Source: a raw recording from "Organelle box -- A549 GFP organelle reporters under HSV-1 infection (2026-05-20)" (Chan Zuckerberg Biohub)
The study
Live A549 human lung adenocarcinoma cells, each well carrying one of eight GFP-tagged organelle markers, are left uninfected or given mCherry-tagged herpes simplex virus 1 (HSV-1) at MOI 3 and imaged on a spinning-disk confocal.

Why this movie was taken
It is one of 16 fields of infected well B5; nine fields of well A5 are the uninfected control for this marker. Fields of one well may overlap and are not independent replicates. Nobody chose this field for what it shows, so it may be uneventful. Four panels show the same field. Top left: GFP-tagged RPL36, a ribosome marker, as a maximum projection that may not span the cells' whole depth. Top right: label-free phase reconstructed from brightfield, one plane. Bottom left: the virus's mCherry, which fills infected cells, one plane. Bottom right: Hoechst (DNA), one plane. There are 8 frames, at 0, 3, 6, 9, 12, 15, 18 and 21 h after virus was added; cells can move, divide or detach unseen between them. Scale 0.349 µm per pixel. Fluorescence is shown with fixed contrast and gamma 0.7; the brightest parts can saturate. Bleaching, drift and focus are not corrected.

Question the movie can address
Do the RPL36 signal, cell shape, mCherry signal and nuclei change over 21 h after virus is added, and if so, when and in which cells?

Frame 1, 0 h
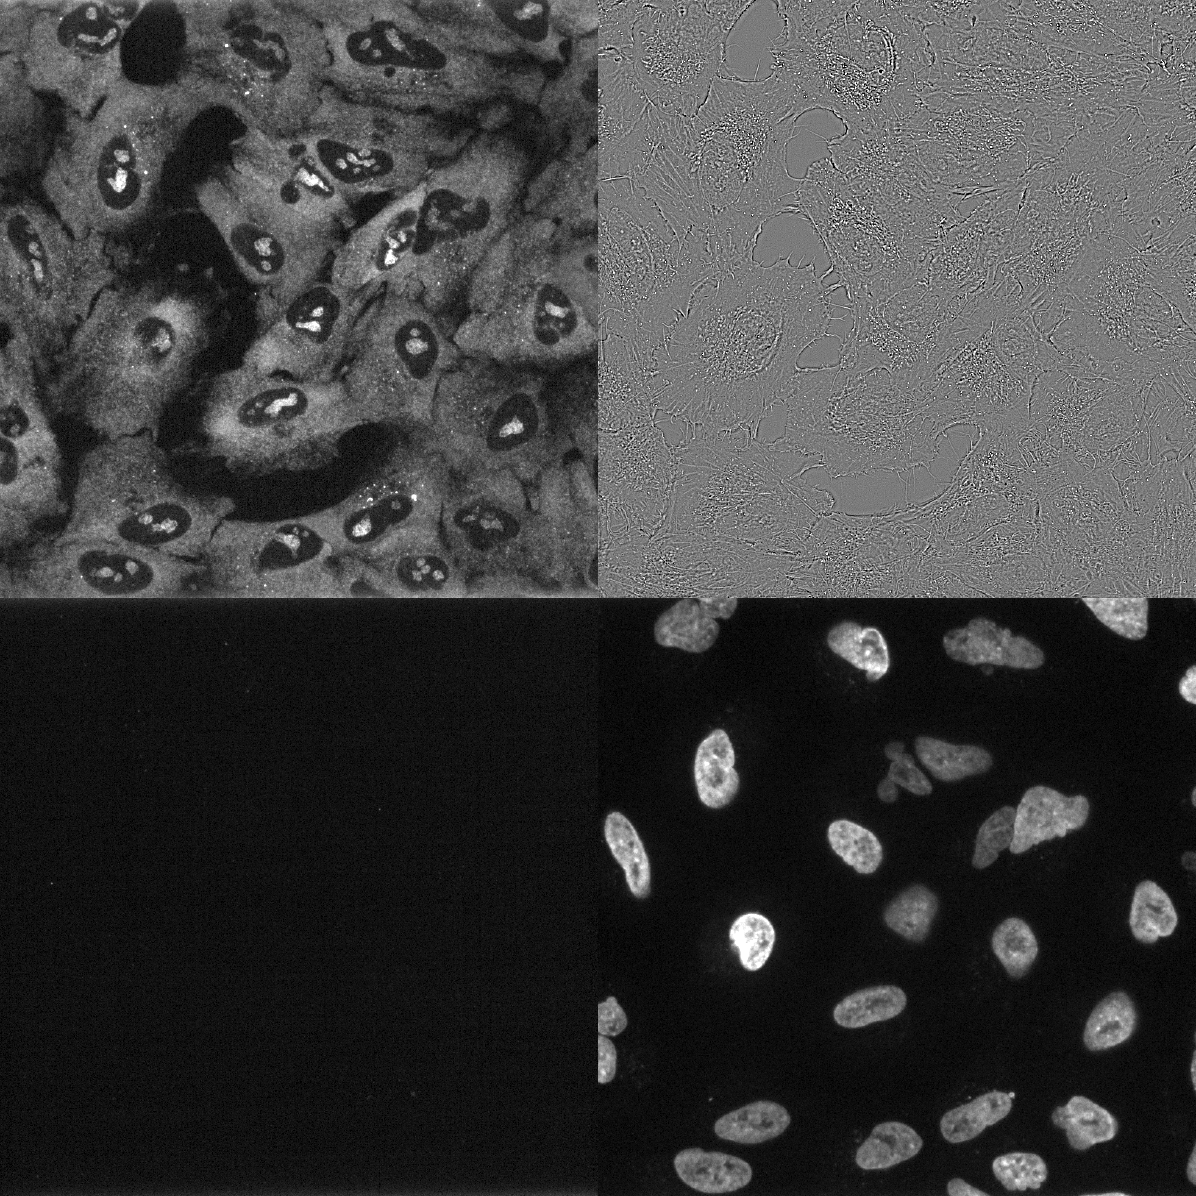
These A549 cells are making ribosomes and have not yet expressed detectable viral reporter. RPL36, a large-subunit protein, is made in the cytoplasm, imported into the nucleus and assembled onto rRNA in nucleoli, and the subunits are then exported to translate mRNA. The tagged protein follows that circuit: it is concentrated in one to several irregular nucleoli per nucleus, sparse in the surrounding nucleoplasm and spread through the cytoplasm. The small bright cytoplasmic puncta in some cells are unidentified; they could be lysosomes or aggregates of tagged protein.

The cells form a flat, nearly continuous sheet with some bare gaps. Phase shows thin spread margins and granular, organelle-rich cytoplasm around the nuclei. Hoechst shows interphase nuclei with no obvious mitotic figures; a few are lobed or fragmented and one is unusually bright, variation that precedes any infection effect.

HSV-1 delivers its genome to the nucleus, and its gene cascade depends on host ribosomes for every viral protein. In other work, its replication compartments displace chromatin and remodel nucleoli, while viral factors degrade host mRNA. At MOI 3 about 95% of cells should ideally receive infectious virus, but mCherry is at background, as expected before viral gene expression. The movie probes whether the ribosome pattern changes as mCherry appears.

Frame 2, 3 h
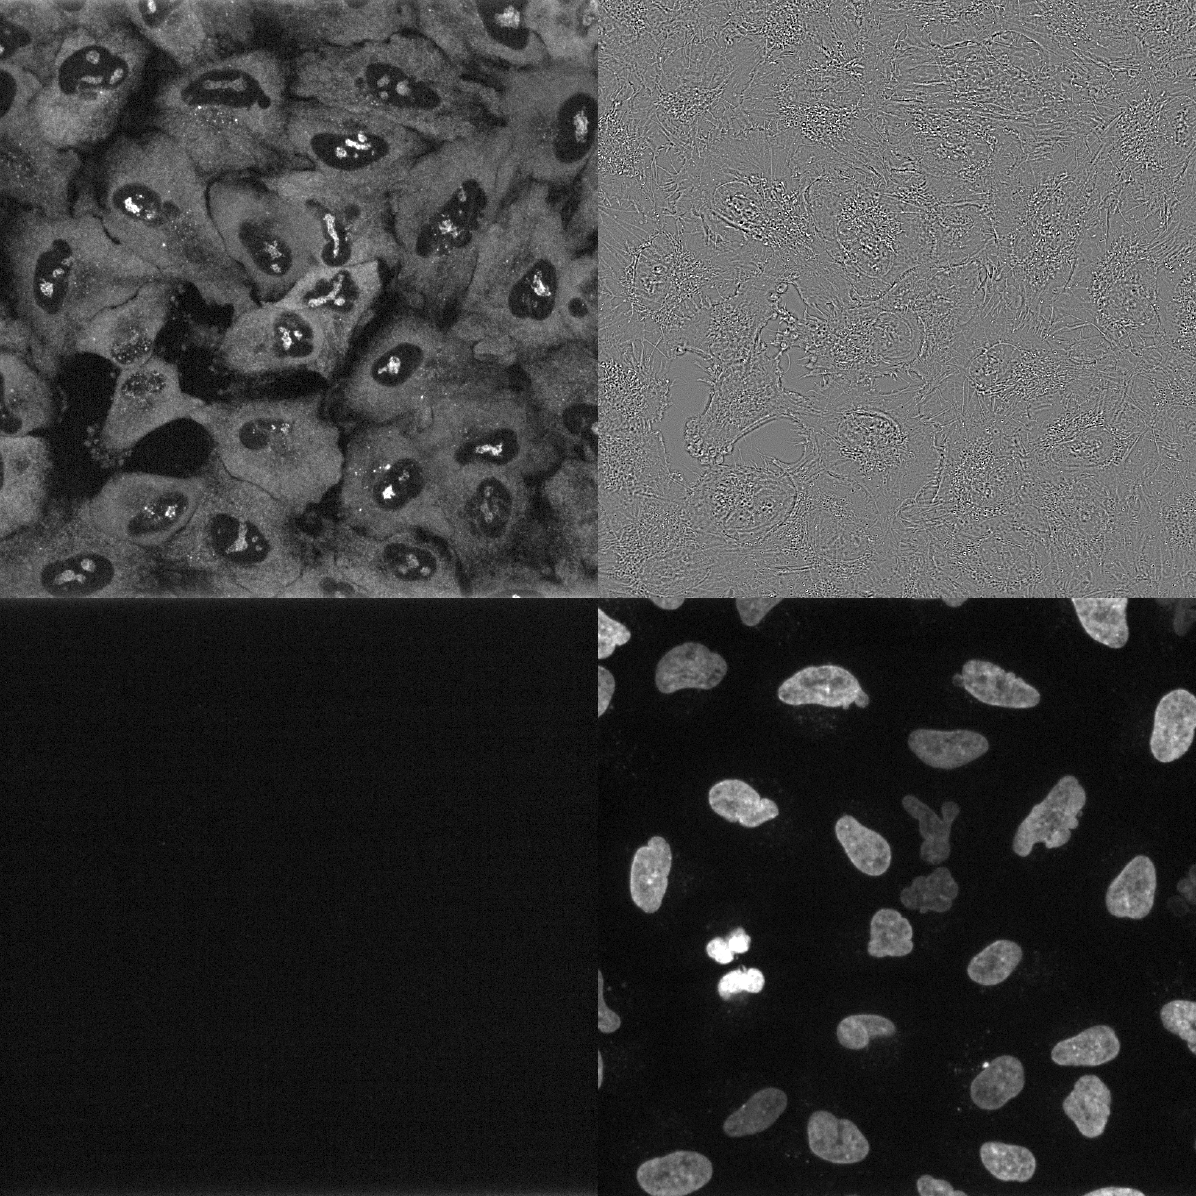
One cell has probably divided: where the unusually bright nucleus lay beside the bare gap, two small cells now sit end to end, each with a compact, very bright Hoechst mass. That earlier nucleus was therefore probably in G2 or early prophase. Paired condensed DNA in separate, still joined cell bodies fits late telophase or early G1 better than apoptosis, though mitosis itself fell between frames.

RPL36 supports this. The daughters' nuclei barely stand out from the cytoplasm and hold many small RPL36 dots instead of large nucleoli. Nucleoli disassemble in mitosis and reform from small bodies, so these dots are probably nucleoli rebuilding. The beaded daughter margins in phase suggest respreading.

Elsewhere cells have moved and partly closed the gaps, while nucleoli remain prominent. mCherry is still at background, so no infected cell can be identified; early viral expression below detection remains possible, and the division does not show the cell escaped virus.

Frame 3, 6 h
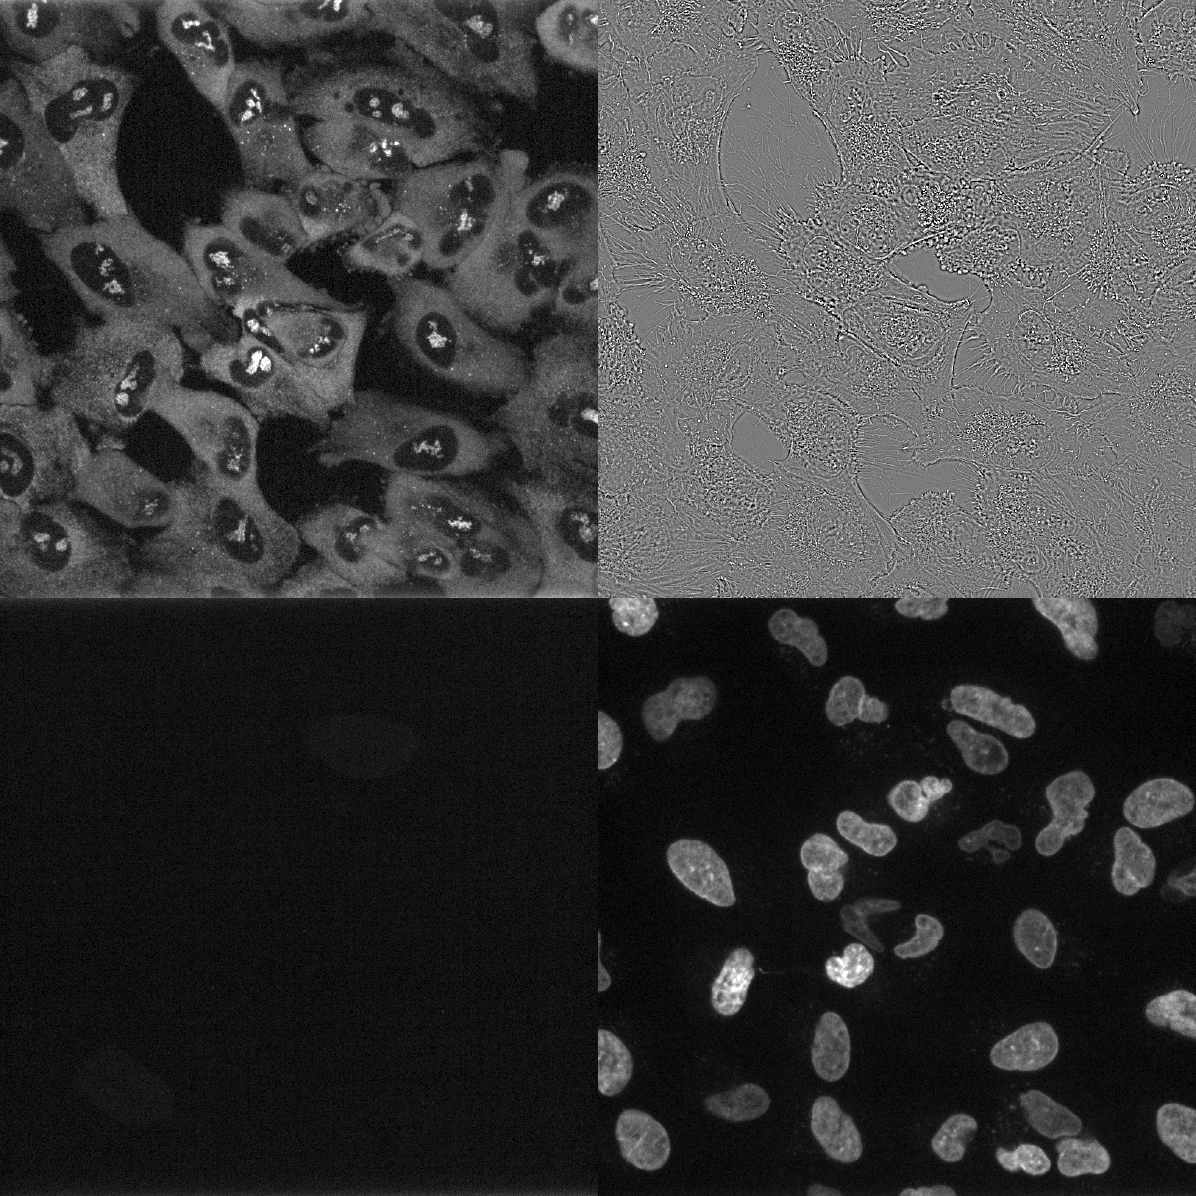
Two cells are now making viral protein: faint mCherry fills one cell in the upper sheet and one in the lower sheet, the first sign that viral genomes are being expressed. The other cells remain below detection, not necessarily uninfected; onset of HSV-1 expression can differ by more than 3 h between cells in other work (PMC5671993). The upper cell keeps bright RPL36-rich nucleoli. The lower one is already changing: what is probably the same cell had bright nucleolar clumps at 3 h, and their peak RPL36 signal has since fallen by about half, so nucleolar decline may accompany the first viral expression here.

The two brightest nuclei are probably the daughters' nuclei. Their chromatin has loosened, they lie apart, and large RPL36 nucleoli have replaced the dots, as expected when ribosome production resumes in G1. A faint Hoechst thread between them suggests a chromatin bridge.

The sheet has opened several new gaps, some spanned by fine retraction fibres, and its coverage has fallen from about 95% to 86% of the field. A small central cell and a few at gap edges already bleb. Most bordering cells lack mCherry, but uninfected fields are filling their gaps over these hours, so ordinary migration alone is unlikely; early infection below detection or a response to the inoculum fits better.

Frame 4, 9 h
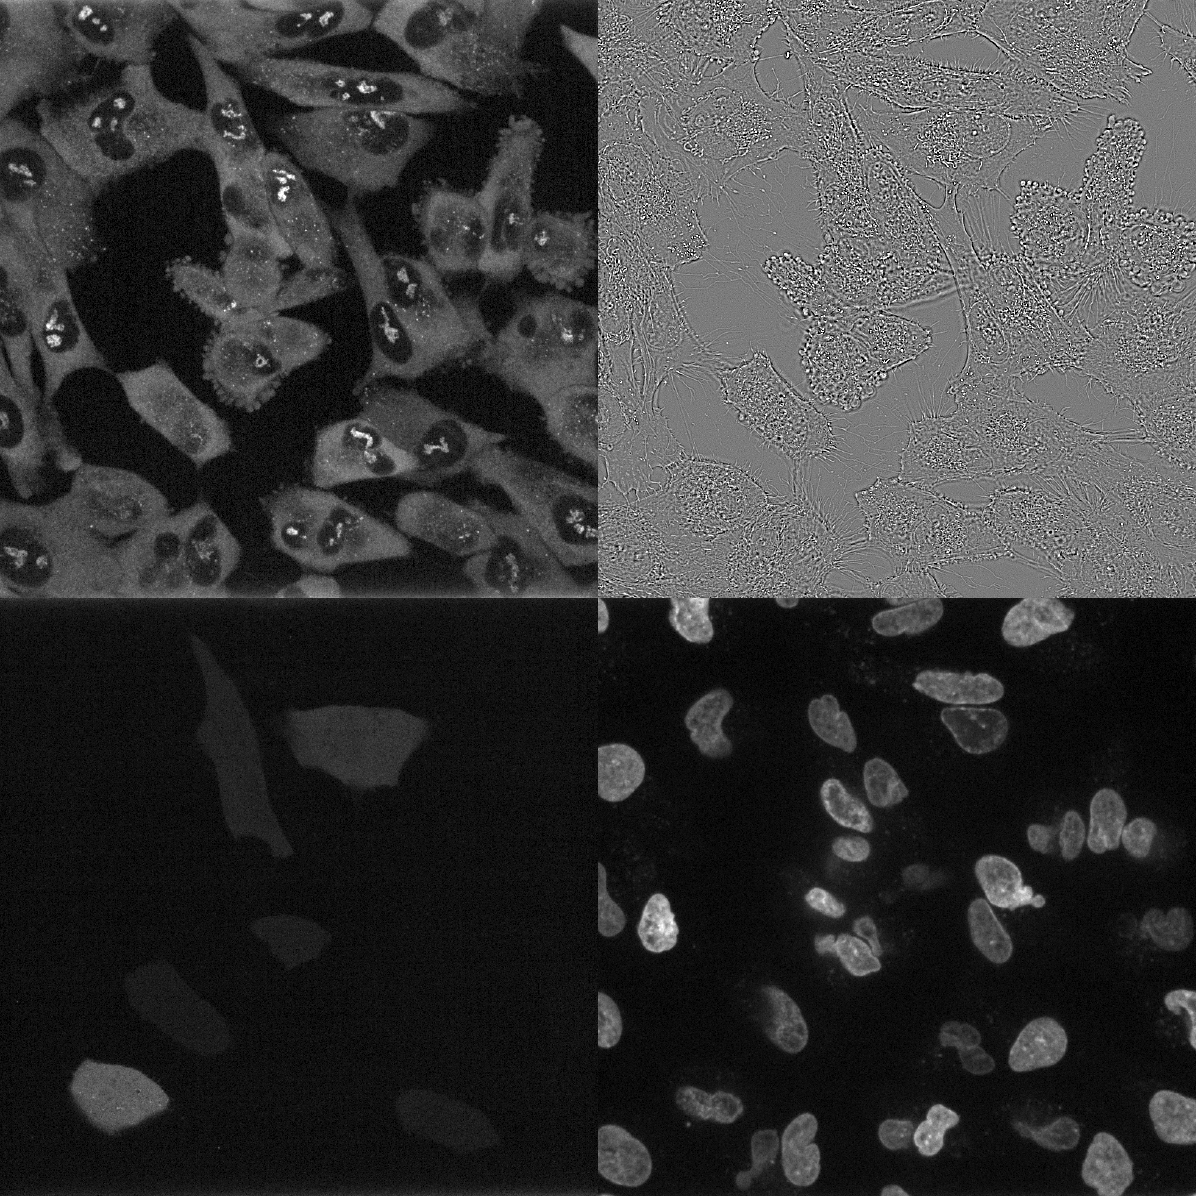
HSV-1 gene expression is now spreading through more cells and strengthening: six contain mCherry. The brightest, low in the sheet, is probably the lower cell from 6 h. Staggered onset still fits uneven entry or genome activation.

The upper mCherry cell shows the clearest nuclear effect. Its chromatin has moved to a thin Hoechst rim around a paler interior, as expected when growing viral replication compartments push chromatin to the nuclear edge (PMC6832731), though no marker here shows them. RPL36 remains bright in its nucleoli, so detectable viral expression need not abolish nucleolar RPL36. In the bright lower cell, by contrast, the nucleolar RPL36 that had weakened by 6 h is now only a faint, diffuse patch. Several other mCherry cells also have weak nucleolar RPL36 and nuclei that barely stand out from the cytoplasm; viral nucleolar disruption is possible, but cell thickening could contribute.

The sheet has retracted further, to about 73% of the field, into separated cells and two clusters with strongly beaded, blebbing margins. Most clustered cells lack detectable mCherry, so early infection, indirect signals or general stress could drive this contraction. Uninfected fields continue to fill in, so ordinary migration does not explain it.

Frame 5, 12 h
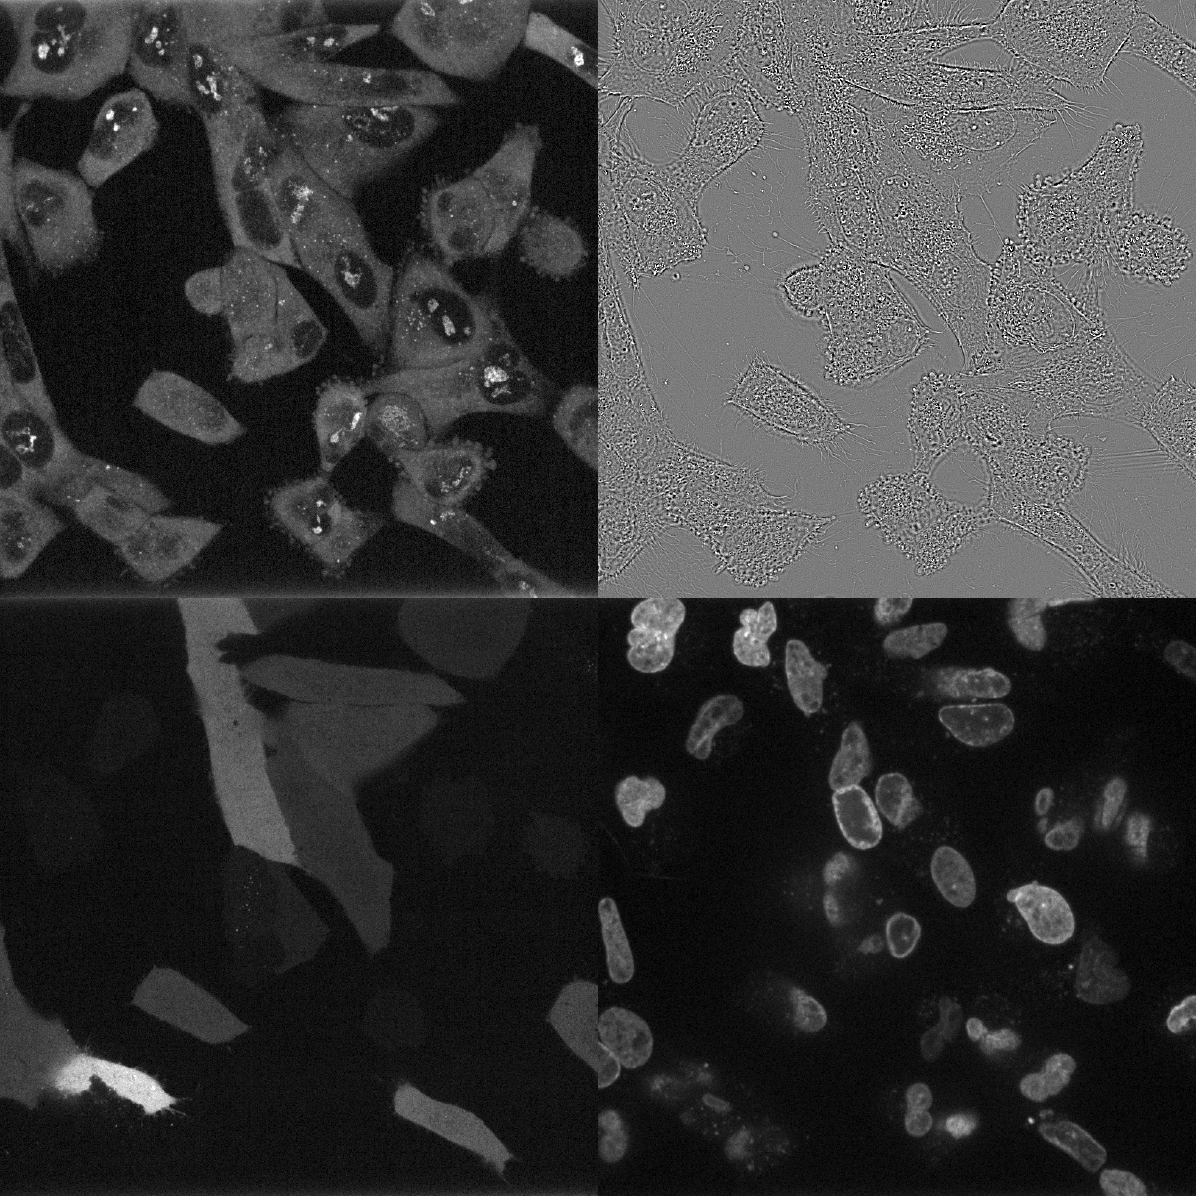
Infection has become widespread by 12 h: roughly ten cells now contain clear mCherry and several more are faint. Output differs among cells. The long upper cell and probably the same lower cell as before have brightened several-fold since 9 h, while the upper cell that was positive at 6 h has changed little. Of the two earliest cells, one now leads and the other lags, so early onset alone did not set the level of expression.

Two nuclei, one in the bright long cell and one in the faintly positive central cluster, now have sharp Hoechst rims, hollow interiors and no bright nucleolar RPL36. Replication compartments probably displaced their chromatin; lost or dispersed nucleoli, or halted nucleolar ribosome assembly, could explain the RPL36 pattern. The early-positive upper cell keeps RPL36 in fragmented nucleoli, so this change does not track mCherry level alone.

Cells in both clusters that were blebbing at 9 h now show faint mCherry, favouring infection that was then below detection. Newly blebbing cells lower in the sheet mostly remain negative, so indirect stress stays possible. Small mCherry puncta have appeared in the central cluster and beside the bright lower cell; lysosomal accumulation or engulfed debris could produce them.

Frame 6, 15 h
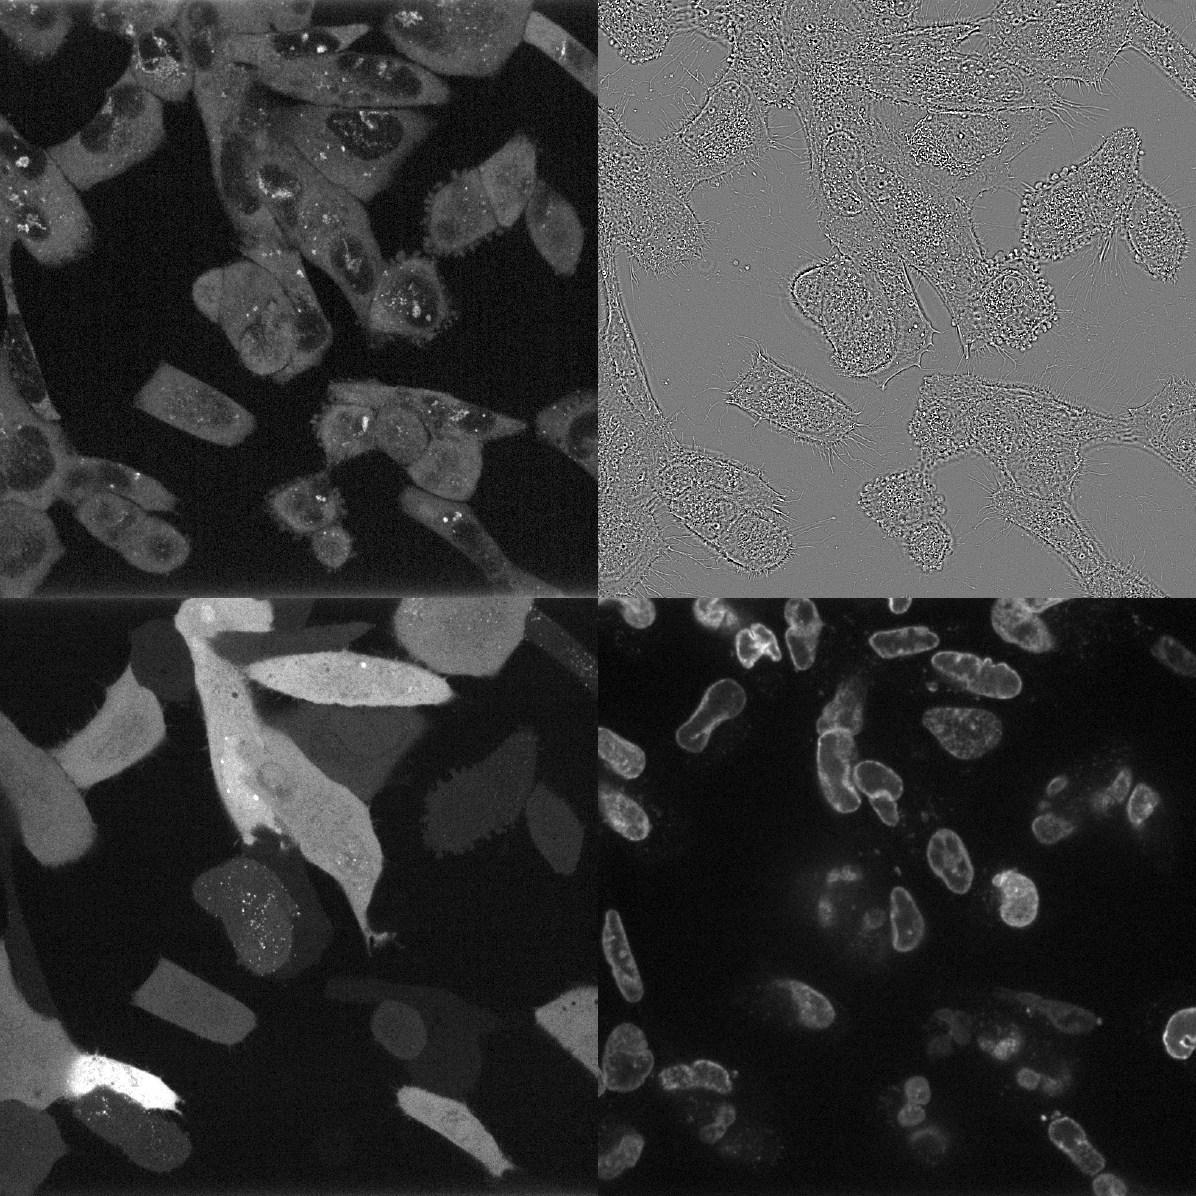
Viral expression now rises steeply across the population. About twenty-five cells contain mCherry. The upper spindle cell and its rounded neighbour have brightened about six-fold within 3 h, and the two left-hand cells have gone from barely detectable to strong. The triangular upper cell, probably the early-positive one, has hardly brightened, so its infection may be slow or restricted; its chromatin is now speckled.

Nuclear remodelling spreads too: more mCherry cells show Hoechst rims around pale interiors, scalloped in the spindle cell, consistent with growing replication compartments. Nucleolar RPL36 is generally thinner, fragmented or gone, while cytoplasmic RPL36 persists. Probably nucleolar assembly is failing while existing ribosomes keep translating; in other work HSV-1 disturbs ribosome biogenesis without stopping rRNA transcription (PMC8303250).

Blebbing looks transient in many cells and tied to early infection. Lower cells that blebbed without mCherry at 12 h, including a lower-left pair, are now smoother and faintly positive, and the right cluster gains mCherry while still blebbing. The cell with the brightest nucleus now blebs without detectable mCherry. This favours early infection, without excluding stress. mCherry puncta have become brighter and more numerous in two clusters, again fitting lysosomal accumulation or engulfed debris.

